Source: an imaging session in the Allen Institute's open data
# Visual cortex holds a still picture, then carries a faint negative of it

Stare at stripes, look away, and you see them with light and dark exchanged. The primary visual cortex (V1) of this mouse seems to have done something similar for an hour. Its neurons usually kept reporting a motionless grating for as long as it stayed on the screen, up to 54 seconds. When the grating was replaced, it left a faint reversed pattern of activity, which faded over about half a minute beneath the response to whatever came next.

The same cells showed a second surprise. Twenty minutes in, the mouse stopped working for water, and the population began to pulse four times a second, in short bouts during which the held picture lost about half its strength. Yet the cortex's first response to each new grating stayed almost as strong as it had been while the mouse was responding.

## The circuit and the experiment

Signals from the retina pass through the thalamus and enter V1 mainly in layer 4, which feeds layers 2/3 above it. Many V1 neurons prefer edges of one orientation. In the classical scheme, "simple" cells also need the light and dark stripes to fall in particular places, while "complex" cells pool simple cells and respond wherever the stripes fall.

This session, from the Allen Institute, followed 3,752 neurons in a six-month-old male mouse, head-fixed on a running wheel. They lay in eight planes, each 400 µm across, from 43 to 319 µm deep, and were imaged about 9.5 times a second. Excitatory and inhibitory neurons alike carried the fast calcium indicator jGCaMP8s, tethered to ribosomes to concentrate it in cell bodies. Activity is given in standard deviations (SD) of each cell's own signal.

The mouse was at an early stage of learning to detect change. A stationary grating stayed on the screen until it switched, without a gap, between vertical and horizontal. A prompt lick earned water, and premature licks postponed the change. There were 333 gratings, with a median duration of 8.9 s. Five minutes of blank screen came before and after, and a 30 s film, repeated ten times, closed the session.

Each orientation came in two versions, here called twins 1 and 2, one being the other turned through 180°. I take this turn to have shifted the stripes, roughly exchanging light and dark. That is an inference from the cells' behaviour, since the images were not available. Which twin came next was about equally likely each time, so the effects of past and present gratings can be separated.

## A picture that does not fade

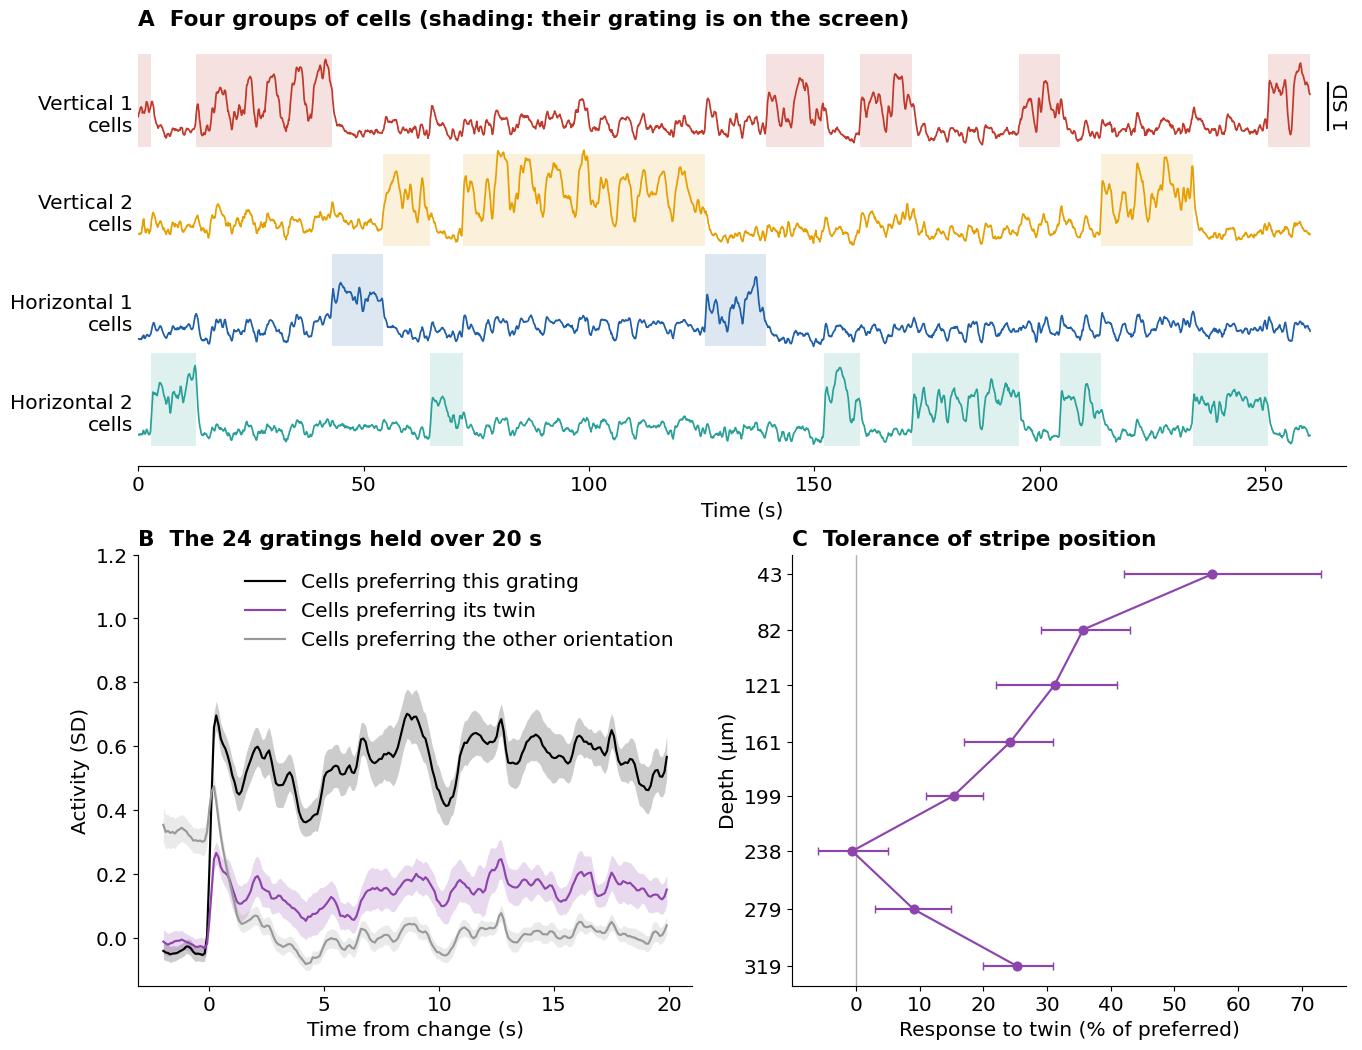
**1. Tuned cells keep responding for as long as their grating stays.** Each change brought a brief rise in 54% of cells, or 34% after subtracting all of the glow from the surrounding tissue, the neuropil. But the response outlasted the change. Between 3 and 6.5 s later, 79% of cells still distinguished among the four gratings, where 1% would by chance. Most did so weakly. In about 880 strongly tuned cells, the grating explained over a fifth of the variation between trials. These cells formed four groups that took turns as the screen changed (panel A).

On the 24 gratings that lasted over 20 s, most of them prolonged by licking, the group preferring the grating rose by 0.68 SD at onset and still stood at 0.56 SD after 15–20 s (panel B). Slow calcium decay flatters this comparison. Firing inferred from the calcium fell to about 44% of its onset level within two seconds, but then fell no further. The plateau is an average: during single gratings the group surged and sank every few seconds, tending to rise with fidgets while the mouse worked. Yet it did not need body movement, being 0.49 SD on trials without wheel movement, licks or reward, against 0.55 SD over all trials.

The population identified the grating on 320 of 329 held-out trials, and on 22 of the 24 long ones during their final two seconds. Continuing input from the thalamus probably supports the plateau, because the pattern collapsed within half a second of the grating's removal. Small eye movements may help to refresh that input. Eye position was not available.

**2. Cells in a middle band care where the stripes fall, and cells near the surface care less.** To a pure orientation detector, twins would be identical. Here the twin of a strongly tuned cell's favourite grating evoked only 17% of the favourite's response, both measured against the other orientation. The share was 8% in cells preferring horizontal and 35% in those preferring vertical.

It changed in an orderly way with depth, for both orientations. Overall it was 56% among the dozen or so tuned cells at 43 µm, 36% at 82 µm and 24% at 161 µm (panel C, with 95% intervals). It reached zero at 238 µm and rose again to 25% at 319 µm. At 238 µm, then, the right orientation with the wrong stripe position was on average no better than the wrong orientation. The upper planes were dimmer, but the difference held among the cleanest quarter of cells: 39% in the top two planes, against 8% at 199–279 µm.

This is the profile expected if simple cells in an input layer are pooled by cells above and below. My guess is that the band near 238 µm is layer 4. However, that depth is shallower than layer 4 usually lies, and no layer marker was available. Cell bodies there were small, 10.5 µm across against 12.6 µm in the deepest plane, but those at 82 µm were just as small.

Stripe position was signalled less steadily for vertical gratings. Nearly all identification errors confused the two vertical twins, and the vertical position signal varied 1.8 times as much between trials as the horizontal one. On four of the 24 long gratings, three of them vertical, the twin's cells took over for 5–19 s although the screen had not changed. Head-fixed mice move their eyes mainly sideways (Meyer, O'Keefe and Poort, 2020). Such movements would slide vertical stripes across the retina while leaving horizontal stripes nearly in place.

## The negative image

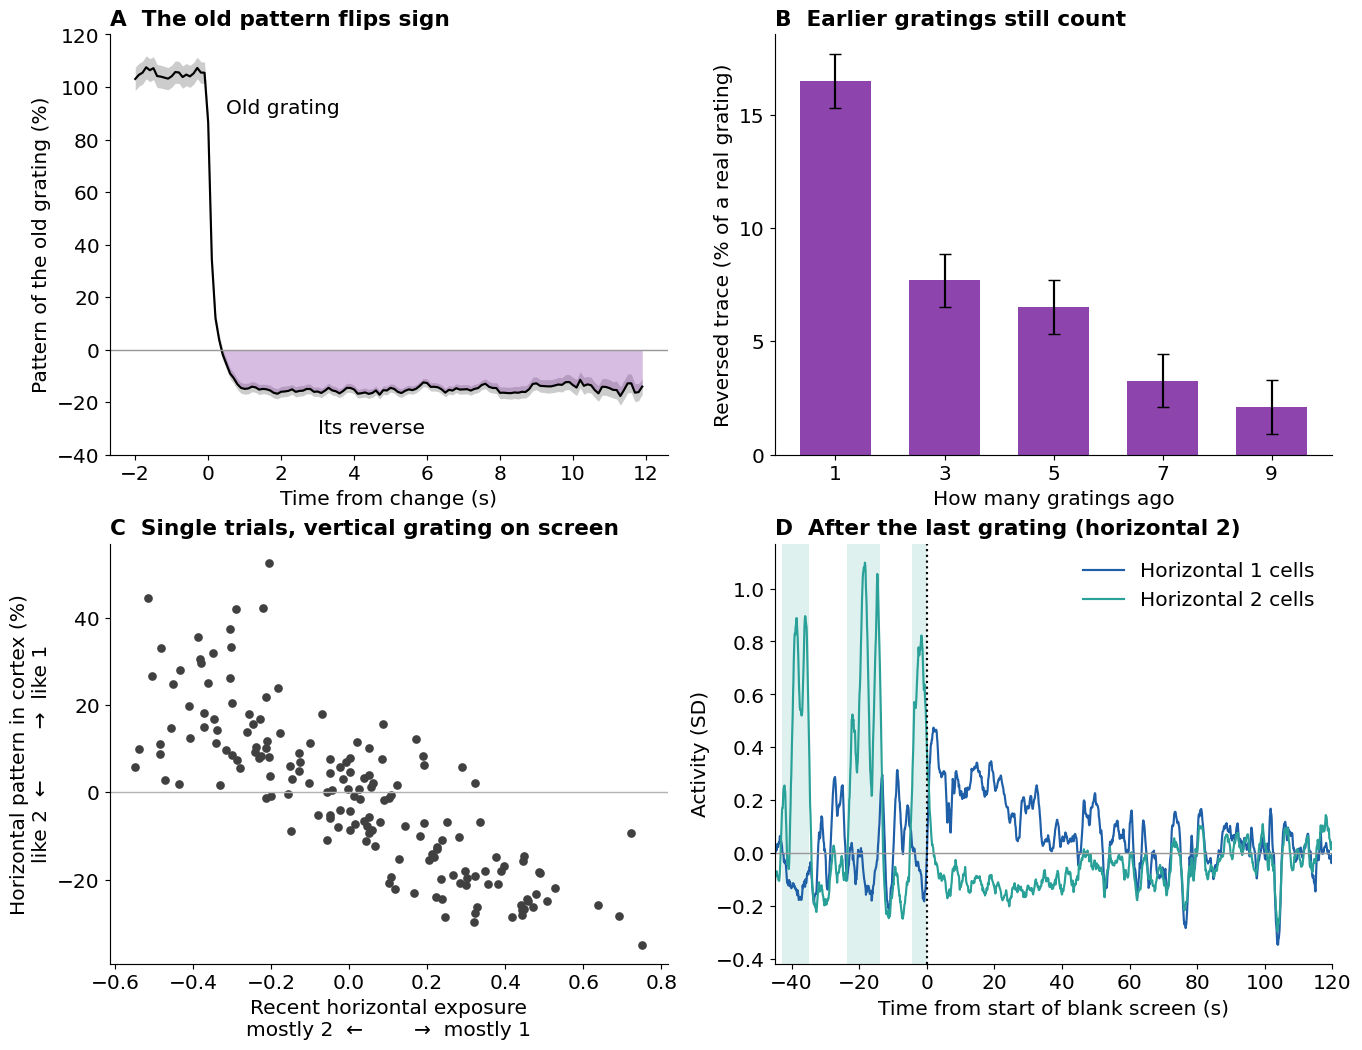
**3. A grating leaves behind the pattern of its twin.** When horizontal 1 gave way to a vertical grating, the horizontal cells did not return to a neutral state. Their balance tipped towards horizontal 2, which had not just been shown. The equivalent happened after vertical gratings. The old pattern crossed zero about 0.4 s after the change, and settled at a reversed level 15% as strong as a real grating's pattern (panel A). Shuffled sequences gave at most 4%. Several seconds into a new grating, the population still revealed which twin had preceded it on 86% of held-out trials, where chance is 50%.

The trace accumulated. It was 12% after gratings shorter than 8 s and 26% after those longer than 16 s. It also survived intervening stimuli: gratings three and five places back still contributed 8% and 7% (panel B). A running tally of exposure that fades with a time constant of about 35 s (95% interval, 23–50 s) fitted best. Such a tally predicted the leftover pattern on single trials, with a correlation of −0.82 for horizontal stripes (panel C) and −0.65 for vertical ones.

Lingering calcium cannot produce this, because it would have the opposite sign. The trace was 15% in inferred firing, 14% on trials when the mouse kept still and 16% after full neuropil subtraction. It was strongest around 238 µm (20%), where cells cared most about stripe position, and weak at 82 and 319 µm (6–8%).

**4. On a blank screen, the negative drives cells whose grating was not shown.** A reversed balance could mean only that recently active cells are tired. The end of the task gave one chance to test this. The last four horizontal gratings all happened to be twin 2, and then the screen went blank (panel D).

The 106 cells that most favoured twin 2 sank below their later resting level, by 19% of their usual response. But the 206 cells that favoured twin 1, whose grating had been absent for 71 s, switched on. For the next half minute they averaged 38% of their response to the real thing, whereas later stretches of blank screen never exceeded 11%. The pattern decayed with a time constant near 39 s. This was a single event, but its decay agrees with the estimate from the whole task.

The likeliest mechanism is local adaptation to light and dark before the cortex. Retina that has lain under a bright stripe becomes less sensitive, so a uniform screen then arrives as reversed stripes. Other work has found rebound signals suited to carry afterimages in retinal ganglion cells (Zaidi and colleagues, 2012), although human experiments argue that cortex contributes too (Dong, Holm and Bao, 2017).

The evidence here is mixed. When the cortical response to a horizontal grating was 45% weaker, during the rhythm described below, the trace it left shrank only from 13% to 11%. That favours an earlier source, though the estimates are loose. Against this, vertical gratings that evoked stronger patterns did leave stronger traces, which could reflect either cortical fatigue or eye position. Simple adaptation also predicts that a held response should sag as its negative builds, and no sag appeared over 20 s. Tired cortical cells releasing their rivals from inhibition remain a possible explanation. Nothing here shows that the mouse saw an afterimage.

## When the mouse stopped working

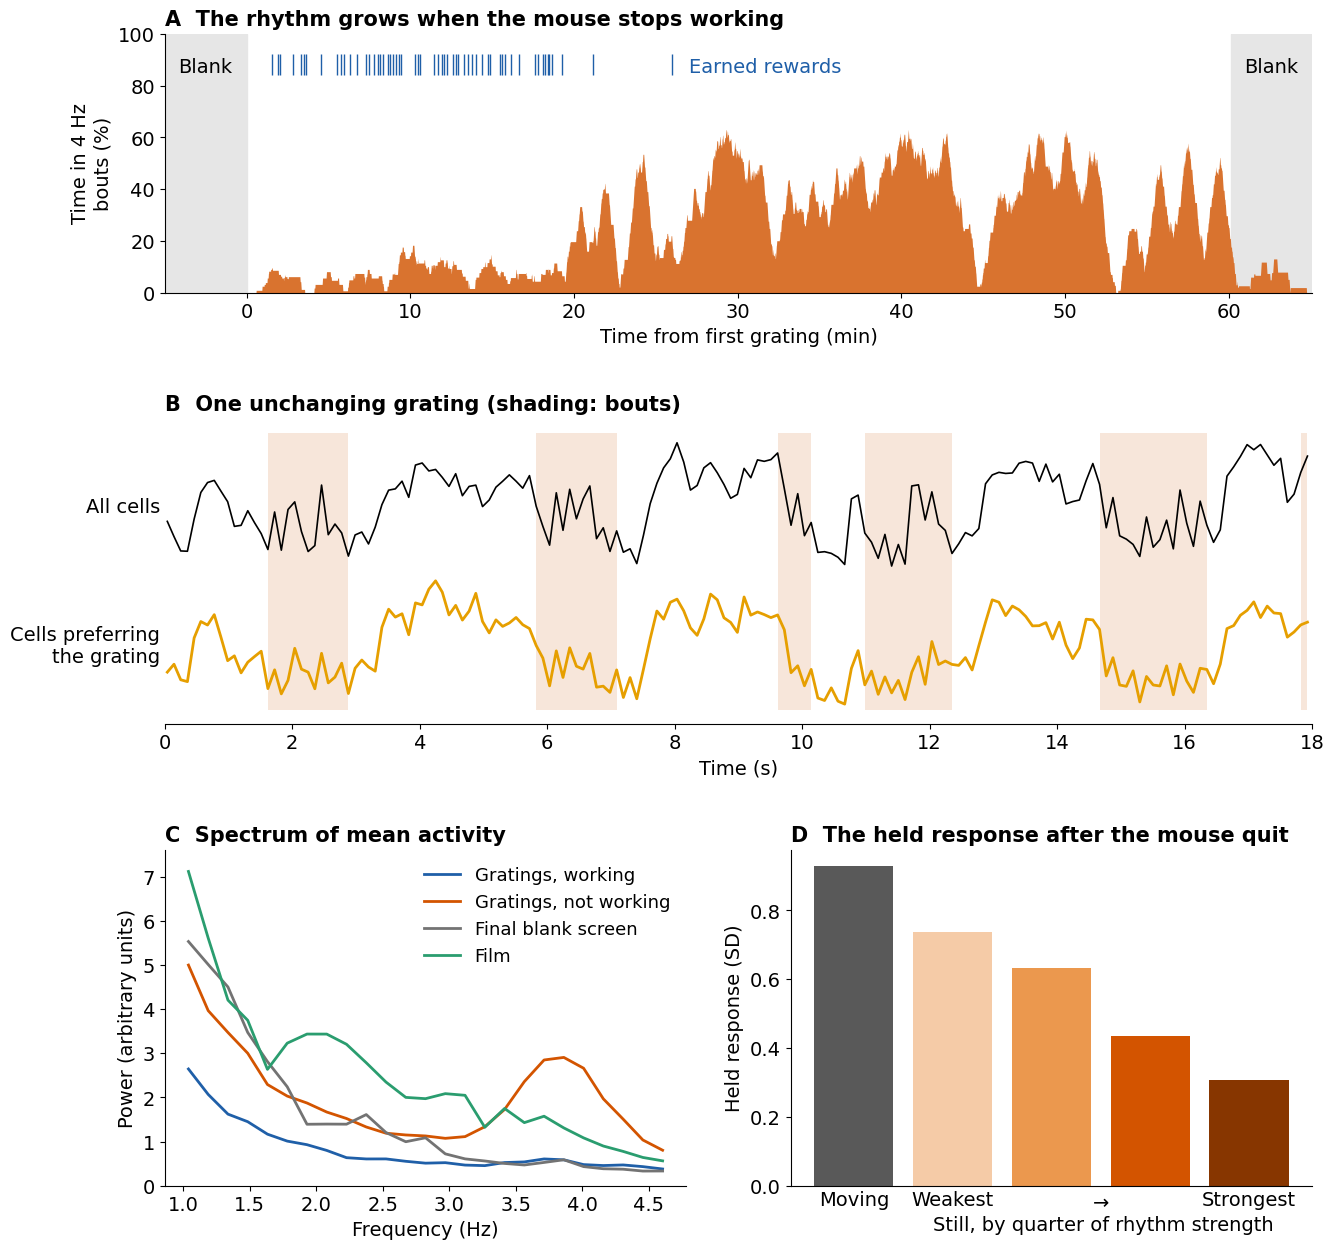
**5. The held picture weakens during bouts of a 4 Hz rhythm.** For the first 20 minutes the mouse earned water on 56 of 80 changes, typically licking after 0.6 s. Chance licking would have caught about one in five. Afterwards it earned water on 2 of 225, leaving aside changes that brought a free reward. It rarely ran at any point, but now it mostly stopped fidgeting too.

As the responding ended, the population began to oscillate strongly at 3.9 Hz, in bouts with a median length of 1.8 s (panels A to C). Bouts, meaning power that the final blank screen reached only 5% of the time, filled 6% of grating time before the mouse quit and 37% afterwards. Stillness explains only part of that rise, since within still periods the share went from 15% to 44%. Movement all but abolished the rhythm.

Stillness and a late hour were not enough, however. When the last grating gave way to the blank screen, power at this frequency fell fivefold and the spectral peak vanished, although the mouse stayed still. The film brought broader, slower fluctuations with no 4 Hz peak. The rhythm may need both an idle animal and a steady pattern to look at.

The rhythm reached every depth. It entrained 94% of cells, or 68% after full neuropil subtraction, and nearly all of them rose in the same half of the cycle. Brain movement from breathing should brighten some cells while dimming others, and should not depend on the screen. Tuned cells also oscillated about 1.5 times as strongly when their own orientation was shown.

While the idle mouse sat still, the held response averaged 0.74 SD in the quarter of time with the weakest rhythm and 0.31 SD in the quarter with the strongest (panel D). Cells preferring the other orientation lost only about 0.1 SD. During the mouse's occasional movements, the held response reached 0.93 SD. These swings left the average unchanged: it was 0.59 SD both before and after the mouse quit.

Other work has described visually evoked 3–5 Hz oscillations that reduce the responsiveness of mouse V1 neurons (Einstein and colleagues, 2017). Such oscillations have been tied to the loop between thalamus and cortex, and likened to the human alpha rhythm (Nestvogel and McCormick, 2022). Probably the same loop is at work here, slipping from steady relay into rhythmic bursts as arousal falls. The thalamus was not recorded, and the rhythm and the weakened response could both follow from low arousal.

**6. The cortex still reports the changes that the mouse ignores.** It would be natural to blame the missed changes on a cortex lost in its rhythm. The cells argue against it. The population's first jump at a change was 0.19 SD on 58 rewarded responses and 0.18 SD on 209 changes ignored later, no reliable difference. Cells preferring the new grating rose by 0.65 and 0.64 SD. The grating could be identified on 98% of trials in both sets. The response to ignored changes was briefer, however. Inferred firing in the preferring cells rose 19% less over the first half second and about 40% less over the next, when licking and reward also separate the trials.

A change also broke the rhythm. Bouts occupied 37% of the time shortly before a change, 16% in the second after it, and 45% two to four seconds later. Fresh input may pull the circuit briefly back into relaying. The failure to lick probably arose beyond V1, perhaps from waning thirst, although time in the session and motivation cannot be separated here.

## Suppressed cells, silent cells and neighbours

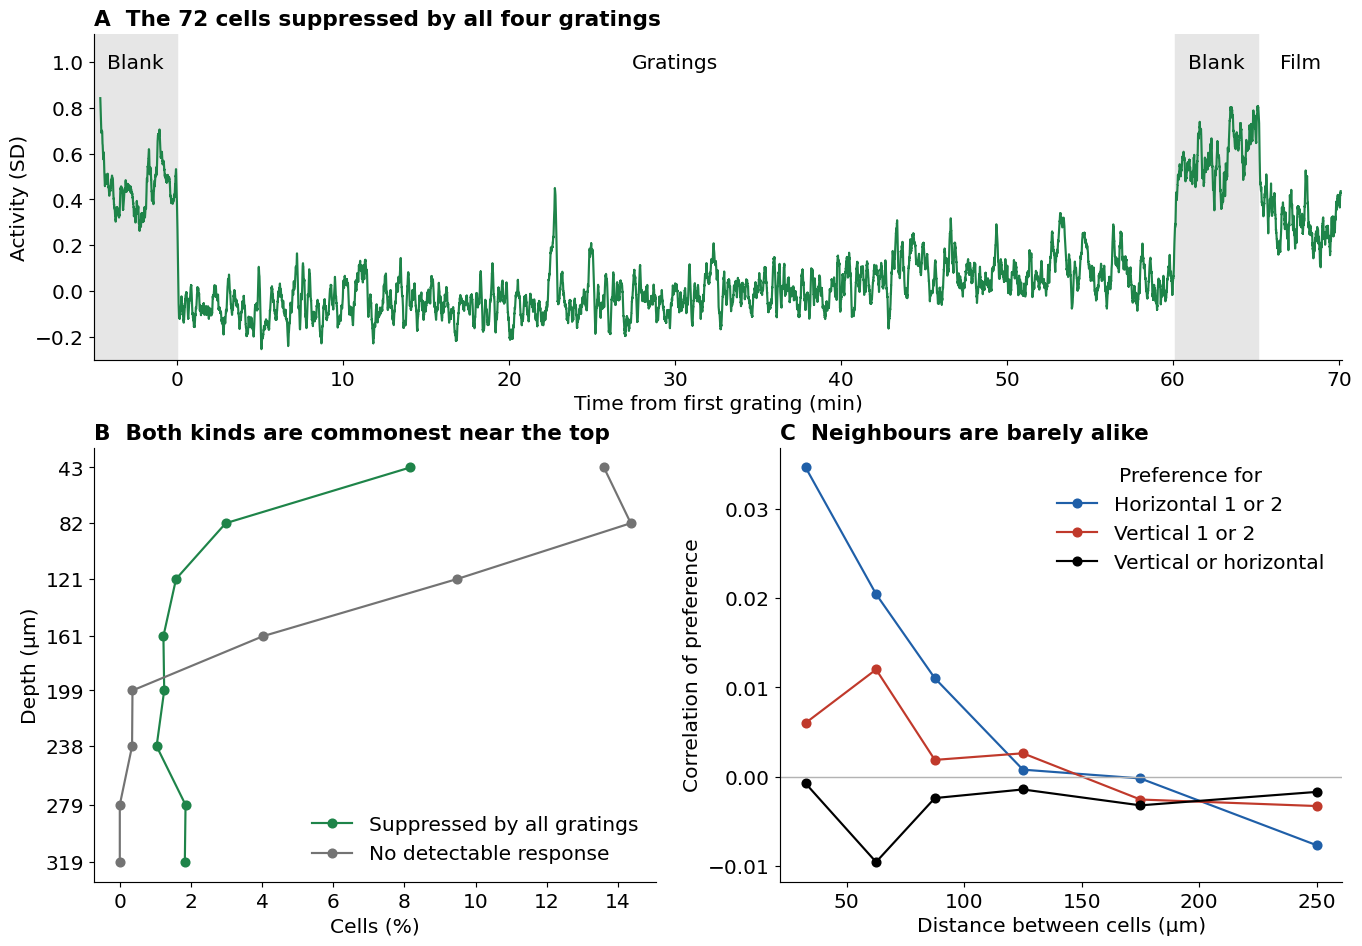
**7. A few cells are held down for the whole hour, and few ignore everything.** Seventy-two cells (1.9%) were less active under all four gratings than during both blank periods. Their activity stepped down when the gratings began and stepped back up an hour later (panel A), which slow drift would not do. The count is rough, ranging from about 20 to 120 with the criterion and the treatment of slow baseline changes. These cells made up 8% of the sparse top plane, presumably layer 1, against 1.7% below it (panel B). They were not blind: 96% followed the film reliably.

Inhibitory neurons that express the peptide VIP are known to be suppressed by high-contrast gratings, probably through inhibition from somatostatin neurons (Millman and colleagues, 2020). Some of these cells may be VIP or layer 1 interneurons, but the label used here cannot tell.

The film drove 81% of all cells, including two thirds of those with no lasting grating preference. Only 177 cells (4.7%) responded detectably to neither gratings, changes nor film, though full neuropil subtraction doubles that number. They formed 12% of the top three planes and 0.2% of the deepest four. That could suggest sparser activity in the upper layers, but 160 of them were among the quarter of cells with the poorest signals. Much of their silence may be a limit of the measurement.

**8. Neighbours share little of their preference.** Cells 15–50 µm apart were no more alike in preferring vertical or horizontal than distant cells were (panel C). This fits the intermingled arrangement known in rodent V1. Preference between the horizontal twins was faintly clustered, with a correlation of 0.035 between neighbours that disappeared beyond about 100 µm. It also appeared between cells stacked more than 70 µm apart in depth (0.022), too far to be one cell seen twice. Cells in a column view the same part of the screen, so they may tend to see the same stripe. But full neuropil subtraction removed over half of this effect, and it was fainter still for the vertical twins.

Trial-to-trial fluctuations, by contrast, were shared widely. Their correlation was 0.12 between neighbours and still about 0.10 at 200–300 µm, as expected if changes of state sweep the whole patch together. Full neuropil subtraction kept this reach but cut the values to 0.04 and 0.03.

## What this circuit reports

In this one mouse, on one day, activity in V1 during a still scene combined three things. One was a lasting report of the stripes on the screen, most exact about their position in a middle band of cells. Another was a weaker, reversed record of roughly the past half minute. The third was the animal's state, with which the lasting report could halve from one second to the next while the first response to a change was spared. One session cannot show whether training alters any of them.

